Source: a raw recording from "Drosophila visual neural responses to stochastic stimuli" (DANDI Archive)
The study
The authors altered ion channel expression in single neuron types of the fly's motion-detection circuit and asked how the timing of excitatory and inhibitory inputs to the direction-selective T4 and T5 cells relates to speed tuning.

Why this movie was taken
It is one of many recordings of Mi1, an excitatory medulla input to T4, made in control flies and in flies with different channel or receptor manipulations. This female Drosophila melanogaster carries RNAi against the sodium channel para in Mi1. One panel: two-photon fluorescence (930 nm excitation) of GCaMP6f, brighter when calcium rises, in the optic lobe of the living fly. The session used visual stimuli, but what was shown during this clip, and when, is not stored; stripes or uniform flicker are probably stray stimulus light. The clip covers 0 to 59.69 s (195 frames, about 0.31 s apart), from raw frames 2535-3314 of 11577, four averaged per frame, so faster changes are blurred. Times assume 13 Hz; the series header says 3 Hz, taken to be an error. Frames appear already motion-corrected, which can leave jumps or black margins; 1 px smoothing, fixed contrast, no bleaching correction. Scale not recorded; orientation may be rotated or mirrored. The clip was not chosen for its content.

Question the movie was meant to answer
How does calcium in Mi1 neurons with para RNAi vary over time during a visual stimulus session, if it varies at all?

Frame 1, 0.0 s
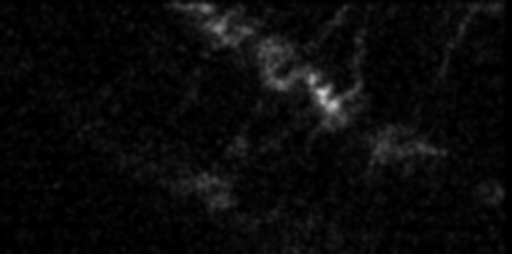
Mi1 neurons repeat once per column across the fly medulla, each carrying one point of visual space. In other work, light hyperpolarizes L1, which then releases less glutamate and relieves inhibition through GluClα; Mi1 depolarizes to brightening, calcium enters, and its terminals in layers M9-10 release acetylcholine onto T4 dendrites in M10. That sign inversion is shared among synapses: removing GluClα from single ON cell types spares their responses, and GABA acting through Rdl contributes too [PMC6845231]. Mi1 arborizes mainly in M1, M5 and M9-10. Much of its signalling is thought to be graded, but the voltage-gated sodium channel Para could amplify or speed depolarization along the neurite. Knocking para down in Mi1 therefore tests whether sodium current shapes the size and timing of the excitation T4 receives; this clip alone cannot compare that with controls.

Here the Mi1 processes form an oblique, broken band of tufted arbors, probably neighbouring columns within one medulla layer, with a fainter patch deeper or shallower that may belong to another layer. Thin neurites run away from the band, one joining its brightest cluster of varicosities. GCaMP6f is dim in most arbors and strong in that cluster, but one frame cannot separate higher calcium from more indicator, denser membrane or better focus. The cells' activity, and whether a stimulus is on, remain unknown until the signal changes.

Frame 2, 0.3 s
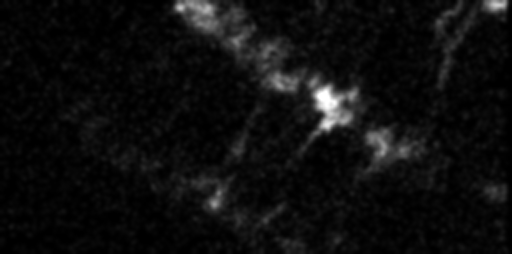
The brain probably shifted in depth here, so the optical section now cuts a different level of the same Mi1 columns, or partly different ones. The neurite that curved into the bright cluster has vanished, while a straight neurite now leaves its opposite side and the neighbouring tufts have changed shape. Calcium binding can brighten GCaMP6f within 0.3 s, but it cannot readily swap one branch for another. Muscle contraction or gut movement often displaces the fly brain this way, and in-plane motion correction would not undo it.

The cluster and most of the band are brighter, yet better-centred varicosities would brighten too, so a calcium rise, with or without a stimulus, is possible but not shown. The new view does clarify anatomy: thin, roughly parallel neurites cross the gap between the band and the fainter patch, supporting the earlier suggestion that these are two medulla layers connected by columnar Mi1 axons. Which layers they are remains uncertain.

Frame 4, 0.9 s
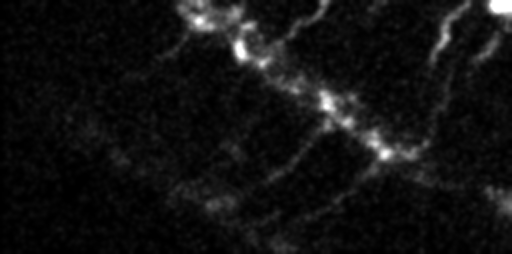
The brain is probably still moving through the focal plane, bringing a new slice of the Mi1 columns into view gradually rather than in one jump. The former bright cluster resolves into smaller, dimmer varicosities, while a tuft farther along the band sharpens and brightens. One axon fades from the gap, and two others now run nearly in parallel from the band toward the fainter patch. Neurites also emerge on the band's opposite side. Calcium could not rearrange branches like this, so these opposite brightness changes are no evidence that some columns were excited and others inhibited. A calcium change hidden beneath the movement remains possible.

The paired axons strengthen the two-layer reading: each probably belongs to a separate column and carries its signal between layers. The large, intense structure at the edge, beyond the band, could be a Mi1 cell body with its primary neurite nearby. If so, the band would lie nearer the medulla surface than the fainter patch, possibly in M1, but it could equally be a dense arbor.

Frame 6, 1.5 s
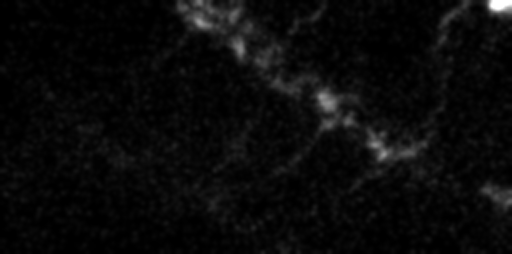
Calcium may now be falling together across several Mi1 columns. From 1.2 to 1.5 s the tufts dim all along the band, most to about half, as do the axons and the fainter layer, while most larger varicosities hold their places. That differs from the earlier swapping of branches. The drop is fast, but GCaMP6f can lose much of its signal in about 0.3 s once calcium entry stops. If the light dimmed over many columns, L1 would depolarize and its glutamate would reopen GluClα, closing Mi1's calcium channels while pumps clear the calcium.

The focal plane is still drifting, though: one neurite beyond the band had already faded by 1.2 s and small tufts change shape. The large bright structure and an arbor-like structure at the edge beyond the band also dim, by roughly a fifth. Defocus or weaker excitation light could therefore explain part of the loss, and no stimulus is known.

A neurite can now be followed more continuously from near the large bright structure to the band's end, which supports, without proving, that this structure is a cell body.

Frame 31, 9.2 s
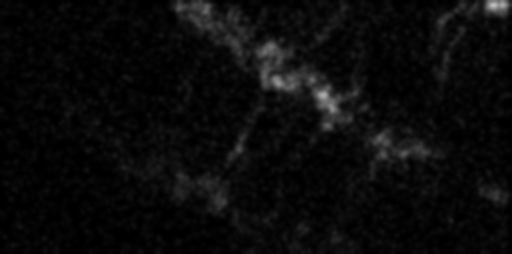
Calcium in the Mi1 columns probably fell together and then rose again. The arbors are much dimmer at 2.8, 4.0 and 5.5 s, partly brighter at 6.8 s and strong again by 8.0 s. The plane had moved at 2.8 s, but at 4.0 to 5.5 s several main tufts and the neurite near the band's end roughly match those at 1.5 s, so defocus alone is a weaker explanation than before. Sustained darkness followed by light would do this through L1, with GluClα closing and Mi1 depolarizing, but no stimulus is known. If the rise is calcium, Mi1 can still make large, shared changes despite para RNAi, as graded voltage and calcium channels would allow.

One caution is that the putative cell body dims and recovers too, so slight defocus or a change in light delivery may contribute.

By 9.2 s the tufts have changed shape and a different axon stands out toward the fainter layer, whose patch is clearer. That last step is mainly brain movement.

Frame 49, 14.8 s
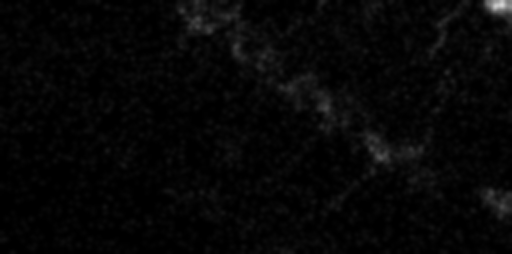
Calcium in the Mi1 columns probably fell again, this time over several seconds. A plane shift between 9.2 and 10.2 s removed the prominent axon and rearranged the tufts. The arbors were strong at 10.2 s, dropped sharply by 11.1 s, then sank further to a low level from 12.9 s; the fainter layer almost disappeared. Several tufts keep their places meanwhile, and the putative cell body stays bright, even brightest near 12.0 s. That weakens a uniform loss of excitation light, though local defocus could still contribute. Reduced calcium entry with continued pumping would explain the fall, whether from darkening through L1 or from adaptation to steady light; the cause is unknown.

From 11.1 to 13.8 s, a neurite runs from the putative cell body to the band's end tuft, from which an axon points toward the fainter layer. This Mi1-like layout strengthens the cell-body reading and the placement of the band nearer the medulla surface. The neurite's break at 14.8 s is probably a small focus change.

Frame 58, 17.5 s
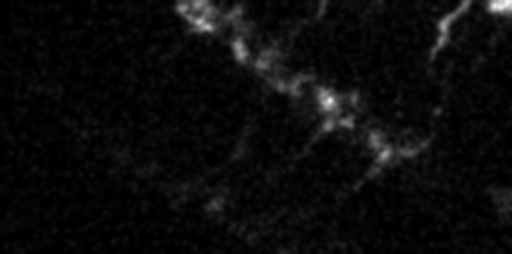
Calcium in the Mi1 columns probably rose again after staying low until about 16.3 s. Tufts along the whole band begin to brighten by 16.6 s without a change of section. At 16.9 s the brain jolts in depth, so other neurites appear and the putative cell body dims, but by 17.2 s the familiar section is back with stronger tufts. By 17.5 s the central and far-end tufts are about two and a half times as bright as at 16.6 s, and axons toward the deeper layer and a tuft within it reappear. Brightening over many columns would do this by hyperpolarizing L1, reducing glutamate at GluClα and letting Mi1 depolarize, but spontaneous or state-dependent activity is also possible. Taking about a second, the rise is slower than GCaMP6f requires, so the drive or calcium build-up may itself be gradual. Any Para left after RNAi could contribute.

A simple increase in excitation light fits poorly, because an arbor-like structure at the edge beyond the band is dimmer at 17.5 than at 16.6 s. The neurite linking the putative cell body to the end tuft is nearly continuous from 15.4 to 17.2 s except during the jolt, supporting the earlier focus explanation for its break. By 17.5 s its middle fades while the stretch near the cell body intensifies and the cell body brightens, so a small plane shift probably exaggerates the last step.

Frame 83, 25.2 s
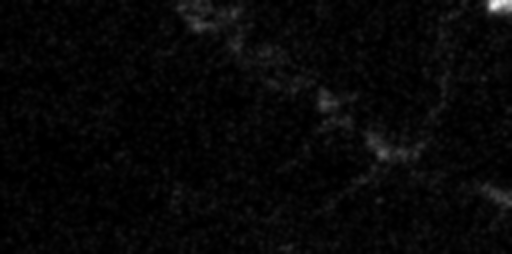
Calcium in the Mi1 columns probably stayed high until about 20 s, then fell for the third time. The arbors dip at 18.8 s, when small branches also shift, and peak at 20.0 s, with the tufts arranged much as at 17.5 s and more axons visible toward the deeper layer. They weaken by 21.5 s, drop further by 22.8 s and are lowest at 25.2 s, when the deeper layer is almost lost. The 21.5 s step is partly a plane shift, but by 22.8 s the main tufts and the kinked neurite near the putative cell body are back in place, only dimmer, which favours reduced calcium entry with continued clearance.

The putative cell body brightens during this fall, so weaker excitation light cannot explain it; slow axial drift still might. The end tuft gains nothing at the peak and loses less afterward, hinting at unequal drive or focus among columns. Slow light changes or spontaneous activity could produce these repeated swings.

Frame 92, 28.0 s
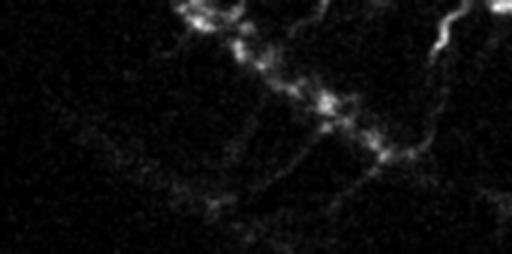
Calcium in the Mi1 columns probably began rising for the third time just before the brain moved. After staying low until about 26.5 s, all the tufts brighten together by 26.8 s, nearly doubling in most columns with their places kept, while the arbor-like structure at the edge dims slightly. Only then, at 27.1 s, does the brain jolt: tufts blur and shift, and the putative cell body nearly leaves the plane until about 27.4 s. By 27.7 s the main tufts are back near their places and much brighter, and they strengthen again by 28.0 s with little movement. That last step also favours calcium entry, though refocusing may exaggerate it. Axons and a tuft in the deeper layer reappear, as expected if depolarization spreads through whole cells, while the edge structure stays dim, arguing against stronger excitation light.

Brightening light acting through L1 remains possible. In other work, active behaviour and octopamine enhance medulla responses, so a state effect could add to the rise. However, the brightening seen before the jolt suggests that this movement did not start it.

The intense neurite near the putative cell body now ends beside the fainter one leading to the end tuft, so the earlier single continuous neurite may really be two overlapping neurites.

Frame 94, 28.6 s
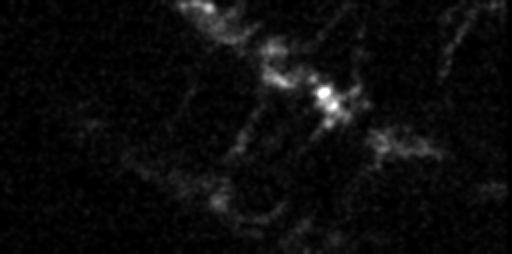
The brain has probably moved in depth again, so this section cuts a different level of the Mi1 columns and calcium cannot be compared directly across it. The change is progressive: by 28.3 s the end tuft's link to its neurite is breaking up and other axons are showing. By 28.6 s the putative cell body has almost left the plane, its neurite is a faint strand, and the end tuft is separated from its neighbour by a gap.

The central tuft resolves into two intense varicosities while the end tuft dims. That could suggest unequal drive to neighbouring columns, but better and worse focus explains it more simply. The central tuft did brighten by 28.3 s before its shape changed much, so calcium may still have been rising or high. A clearer tuft and a curved process now appear in the deeper layer, probably a newly sectioned arbor.

Coming about 1.5 s after the jolt, this suggests continuing muscle or gut movement, which leaves a link between activity state and the calcium rise possible but unproven.

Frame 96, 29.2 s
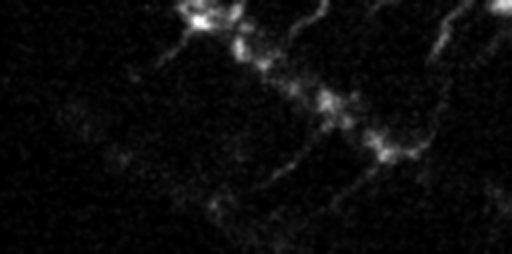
The brain is probably still moving in depth, so the section now passes through another level of the Mi1 columns and calcium cannot be compared across it. By 28.9 s the putative cell body has returned and straight axons emerge from the central and end tufts toward the deeper layer, while the previous column's axon fades. By 29.2 s the central tuft is much dimmer and its neighbours have changed shape, but a varicosity at the far end of the band is intense and carries a newly visible axon. These opposite changes fit resectioning better than uneven excitation of columns, although a calcium fall could be hidden in the central tuft.

Axons leaving several tufts on the same side strengthen the columnar layout. The end tuft's neurite now hooks up past the tip of the intense neurite and points toward a faint strand near the putative cell body, which supports two overlapping neurites rather than one.

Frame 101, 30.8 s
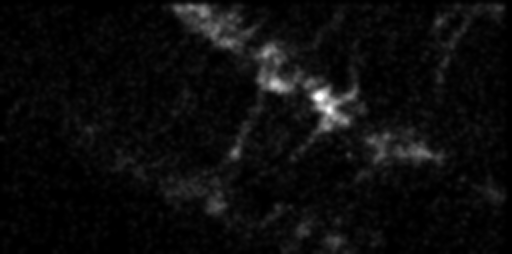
Calcium in the Mi1 columns may have dipped briefly and then risen, but the brain was still moving in depth, so only part of this sequence is informative. Most tufts weaken through 29.8 s; the putative cell body dims too, so defocus could explain that loss. By 30.2 s a new section shows a different column's axon. From 30.2 to 30.5 s, however, this axon and the main tufts largely keep their places while the central tuft, its neighbour and the deeper layer brighten. That favours depolarization and calcium entry, although better focus could add to it, and the end tuft gains little. Whether light, acting through L1, or internal state drove it is unknown.

By 30.8 s the central tuft has a neurite on its outer side and an axon toward the deeper layer, as expected of a Mi1 cell. The neighbour's axon carries a swelling near the deeper patch, perhaps an M5 varicosity. Two strands near the putative cell body at 30.5 s further support two overlapping neurites.

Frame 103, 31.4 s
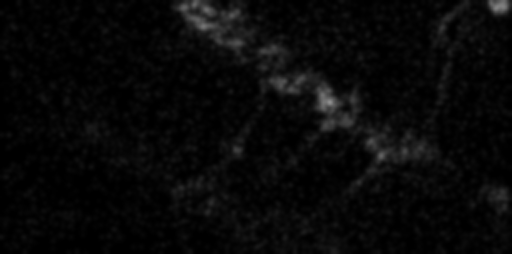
Calcium in the Mi1 columns may be falling again, but the brain is still moving in depth, so the size of any fall is uncertain. At 31.1 s the central and neighbouring tufts have dimmed, while the outer part of the end tuft brightens and an axon from a farther column appears, a mixture that points to resectioning. By 31.4 s the loss is more widely shared: most tufts are weaker and the deeper layer has nearly gone. The neighbour's axon and its swelling stay roughly in place but fade, which makes reduced calcium entry with continued clearance plausible, whether light acting through L1 or internal state caused it.

The putative cell body returns as the arbors dim, so weaker excitation light is unlikely, but its return confirms a plane change. Two separate strands now run near it, further supporting overlapping neurites. The end tuft also shows an axon toward the deeper layer, as expected of another Mi1 column.

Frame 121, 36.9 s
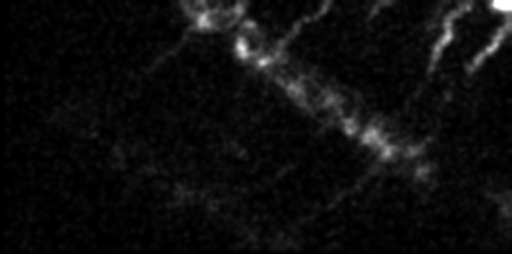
Calcium in the Mi1 columns probably completed its fourth fall, stayed low, and was just starting to rise when the brain moved in depth. Most arbors are already much dimmer at 32.3 s and stay weak through 35.1 s, while the main tufts keep roughly their places and the putative cell body remains bright. That supports the fall suspected at 31.4 s and fits reduced calcium entry with continued clearance better than weaker excitation light. At 35.4-35.7 s everything dims further, the cell body included, so this brief extra loss is probably defocus. By 36.0 s the cell body is back to its earlier level and the central and end tufts and a neighbouring axon are stronger than at 35.1 s, so calcium entry was probably resuming, whether from light acting through L1 or from internal state. The band keeps strengthening through 36.6 s.

At 36.9 s the section cuts a different level, so the much brighter band cannot measure that rise. The new view shows one neurite leaving the putative cell body and a second running alongside it. This further supports overlapping neurites, and the one reaching the end tuft from 32.3 to 36.0 s may therefore belong to another cell. A third neurite joins a farther tuft from the same outer side, as expected if cell bodies lie there.

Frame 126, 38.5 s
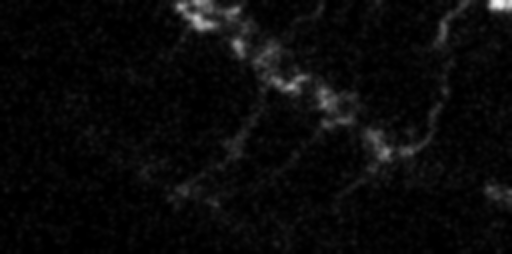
Calcium in the Mi1 columns probably stayed high while the brain moved back in depth toward the level seen before 36.9 s. By 37.5 s, the cell body's own neurite has left the plane, the tufts have rearranged, and the neighbouring tuft's axon with its swelling has reappeared. At 37.8 s, the tufts dim in place and afterward recover only slightly. A small fall in Mi1 calcium is possible, but neurites fade then too, so defocus is as likely. Even so, at 38.5 s most tufts are about two and a half to four and a half times as bright as in the low at 35.1 s, while the putative cell body and edge structure differ little. That supports the rise suspected at 36.0 s, although the planes match only roughly.

By 38.5 s, one axon can be followed from the tuft beside the central one through its swelling into an arbor in the deeper patch. This is the clearest evidence so far that Mi1 cells link the two layers. The swelling lies about halfway, which would fit M1, M5 and M9-10, though this remains a guess. The end tuft's neurite is again nearly continuous, but its upper end is offset from the intense neurite and at 37.2 s lay between the two, so its cell of origin is unresolved.

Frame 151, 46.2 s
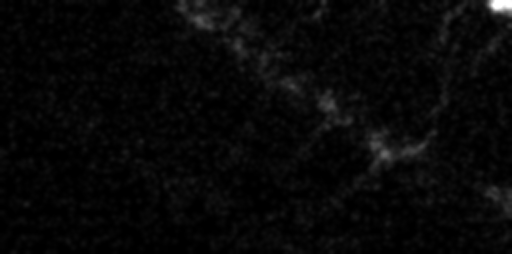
Calcium in the Mi1 columns probably peaked near 40.9 s, then fell for the fifth time. Several tufts strengthen largely in place by 39.7 s. The brain moves in depth at 40.0-40.6 s; at 40.9 s the far-end tuft, its newly sectioned axon and the deeper layer stand out, so the plane change inflates that peak. The arbors dim through 42.5 and 43.7 s, reach a low near 44.9 s and are still weak at 46.2 s. Larger depth jolts at 45.2-45.8 s bring quite different sections into view, yet every level crossed is dim, which a slip away from bright arbors would not easily give. By 46.2 s the familiar tufts are back, far dimmer than at the peak while the putative cell body is bright, favouring reduced calcium entry with continued clearance over weaker excitation light.

The lows now recur about every 10 s, near 5, 15, 25, 35 and 45 s. That regularity strengthens a periodic light stimulus acting through L1 over irregular state changes, although an intrinsic rhythm remains possible. Alternating 5 s light and 5 s dark flashes, which drive Mi1 calcium in other work [PMC6845231], would have this period. The end tuft again loses less than the far end, so drive, baseline or focus may differ among columns.

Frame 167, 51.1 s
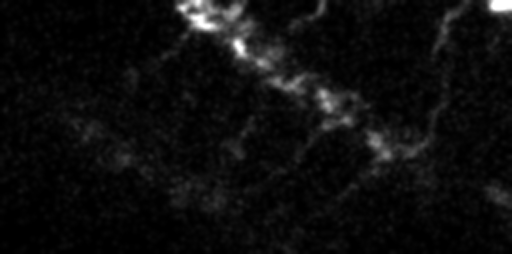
Calcium in the Mi1 columns probably rose again, unevenly at first and then strongly after 49.5 s. The tufts brighten modestly in place at 47.1 s, and a depth shift at 47.7 s swaps the section. The familiar tufts return at 48.6 s, still only moderately bright, and are weak and diffuse at 49.5 s, when the cell body also fades, so defocus is likely there. By 51.1 s, in a plane close to that at 46.2 s, most of the band is far brighter and the central axon, the neighbour's halfway swelling and the deeper layer reappear. The edge arbor barely changes, favouring calcium entry over stronger excitation light, though sharper focus contributes.

The far end gains most and the end tuft least, as before. This sixth high extends the roughly 10 s rhythm, which fits periodic brightening acting through L1. However, the brain also moved early in the rises near 27, 37 and 47 s, so rhythmic behaviour, or movement evoked by a stimulus, remains possible.

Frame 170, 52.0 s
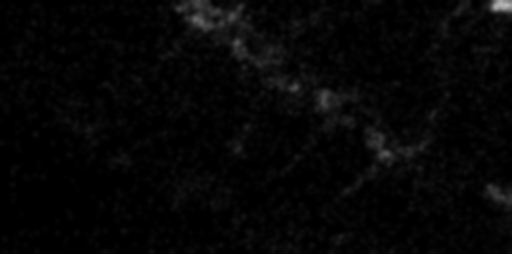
Calcium in the Mi1 columns probably began its sixth fall. The central, neighbouring and far-end tufts dim in successive steps from 51.1 to 52.0 s while largely keeping their places, and the deeper layer almost disappears. A loss spread over about a second is compatible with calcium entry shutting down while pumps and GCaMP6f unbinding follow. Darkening could cause this if L1 depolarizes and its glutamate reopens GluClα on Mi1.

The edge arbor stays about as bright, which argues against weaker excitation light. Some defocus is likely, because the neurites near the putative cell body fade and the cell body itself dims by 52.0 s. The halfway swelling also weakens and partly returns, as a small focus wobble would do.

Falls have now started near 1, 11, 21, 31, 41 and 51 s, which strengthens a periodic drive, probably the stimulus. No large jolt accompanies this one. The end tuft and its axon again lose least, so drive, baseline or focus still seems to differ among columns.

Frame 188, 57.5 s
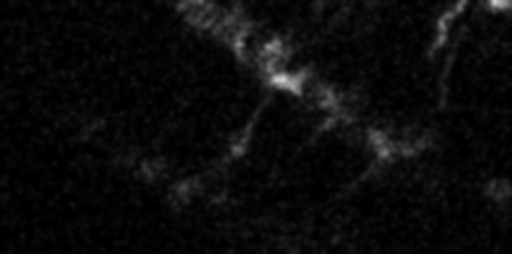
Calcium in the Mi1 columns probably stayed low until about 57 s and then rose again. The arbors are weakest near 54.8 s, with the deeper layer almost lost, although depth shifts at 55.4-56.6 s prevent exact comparison. By 57.2 s most tufts are brighter in place, and by 57.5 s the tuft beside the central one is intense, and its axon, halfway swelling and deeper arbors reappear. The section still differs from that at 56.6 s, so refocusing exaggerates the jump in this column. The edge arbor stays dimmer than in the earlier lows, arguing against stronger excitation light.

Another low near 55 s followed by a rise extends the roughly 10 s rhythm. Periodic brightening, relieving GluClα inhibition through L1, remains the best guess. Movement again comes shortly before the rise, but also occurs during the low, so movement alone does not predict high calcium.

The central and end tufts gain far less than the intense one, which could mean unequal drive among columns but is more simply explained by which arbor is in focus. Near the putative cell body, a fainter neurite now runs beside the intense one, again supporting two overlapping neurites.

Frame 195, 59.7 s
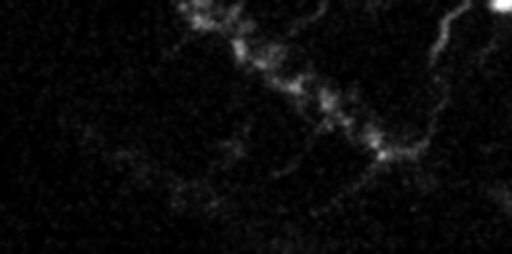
Calcium in the Mi1 columns probably stayed high until the clip ends. At 57.8 s the intense tuft beside the central one and the end tuft strengthen in place. Depth movement then obscures the path: at 58.2 s a new neurite joins that intense tuft from its outer side, and at 58.5 s even the putative cell body fades, so the dimming there is largely defocus. By 59.4 s the section resembles that at 57.8 s, and the columns differ in direction: the intense tuft and its halfway swelling are weaker, while the central and far-end tufts are stronger and the end tuft hardly changes. A small change of plane explains that mixture better than a fall in calcium. At 59.7 s everything is somewhat dimmer, the cell body and edge structure included, so this too may be focus. The fall expected near 61 s lies beyond the clip.

At 57.8 and 59.4 s the end tuft's neurite can be traced past the intense one as a separate, fainter strand, the best support yet for two overlapping neurites.

Overall, Mi1 cells with para RNAi probably still make large, shared calcium swings about every 10 s, roughly threefold in brightness in most tufts, though this clip cannot show whether para knockdown altered them.

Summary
Mi1 cells repeat once per medulla column and relay brightening to T4. In other work, light hyperpolarizes L1, which relieves glutamate's inhibition through GluClα, with a share from GABA acting on Rdl, so Mi1 depolarizes and calcium enters [PMC6845231]. Here para RNAi should reduce Mi1's sodium current. The Mi1 tufts form a band, joined by thin axons to a fainter layer; the axon of the tuft beside the central one carries a swelling about halfway (38.5 s). A putative cell body lies on the opposite side, so the band is probably nearer the medulla surface.

Calcium probably rose and fell together across the columns about every 10 s. It was high at 0.3–1.5, about 7–11, 17–21, 27.5–31, 37–41.5 and 47–51.5 s and from about 57 s to the end, and low between. Periodic light acting through L1 is the best guess, but an intrinsic or behavioural rhythm is possible. Repeated brain movement in depth, near 0–3, 9–10, 16.9, 27–31, 35.7–37, 40–42.8, 45–46, 47.7–50 and 55–59 s, changed which processes were in view and distorted peak sizes.

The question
Yes, very probably. Calcium in these para-RNAi Mi1 cells varies in large swings shared by several columns, with a period close to 10 s. Between lows and highs chosen for similar cell-body and edge-structure brightness, most tufts and the deeper layer brighten about threefold. The putative cell body and the edge structure, which follow focus and excitation light, do not share the rhythm, so neither is a likely cause. The falls at 20.3–25.2 and 51.1–52.0 s and the first brightening at 26.5–26.8 s, before the brain jolted, occur with the tufts largely in place.

The period would fit alternating 5 s light and dark flashes, which drive Mi1 calcium in other work [PMC6845231]. Clips from another para-RNAi fly and from a fly expressing NaChBac in Mi1 also vary with a period near 10 s, which favours a timed stimulus over an internal rhythm. The control clip examined does not, but its stimulus may differ. Without stimulus timing, light responses cannot be identified, and para's effect cannot be judged. Depth movement keeps the amplitudes approximate.

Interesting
1. The end tuft changes less than the others, about 1.6-fold against about threefold over the cycles, from a similar low level. Its column may receive weaker drive or hold higher resting calcium, but its thick neurite, tilt or focus could explain this. Confidence is moderate for the difference, low for the cause. Volumetric imaging with a calcium-insensitive red marker and receptive-field mapping would test it.

2. Brain movement clustered around several rises, near 16.9, 27, 36–37, 47 and 55–56 s. Behaviour might modulate Mi1, or a stimulus might evoke both. But tufts brightened before the jolts at 16.9 and 27.1 s, and movement also occurred during highs and lows, so movement probably does not start the rises. Confidence is low. Filming the legs and abdomen during imaging, in darkness and with known stimuli, then blocking octopamine signalling, would separate these.

3. The putative cell body did not follow the arbors: its brightness has no 10 s rhythm. Calcium may be compartmentalized in Mi1, perhaps because little depolarization reaches the cell body. Clipping is not the whole explanation, since it affects only part of the cell body in about a third of the frames, but focus moves its signal strongly and its cell may not supply these tufts. Confidence is low. Single-cell labelling with volumetric calcium and voltage imaging, with and without para RNAi, would test this.

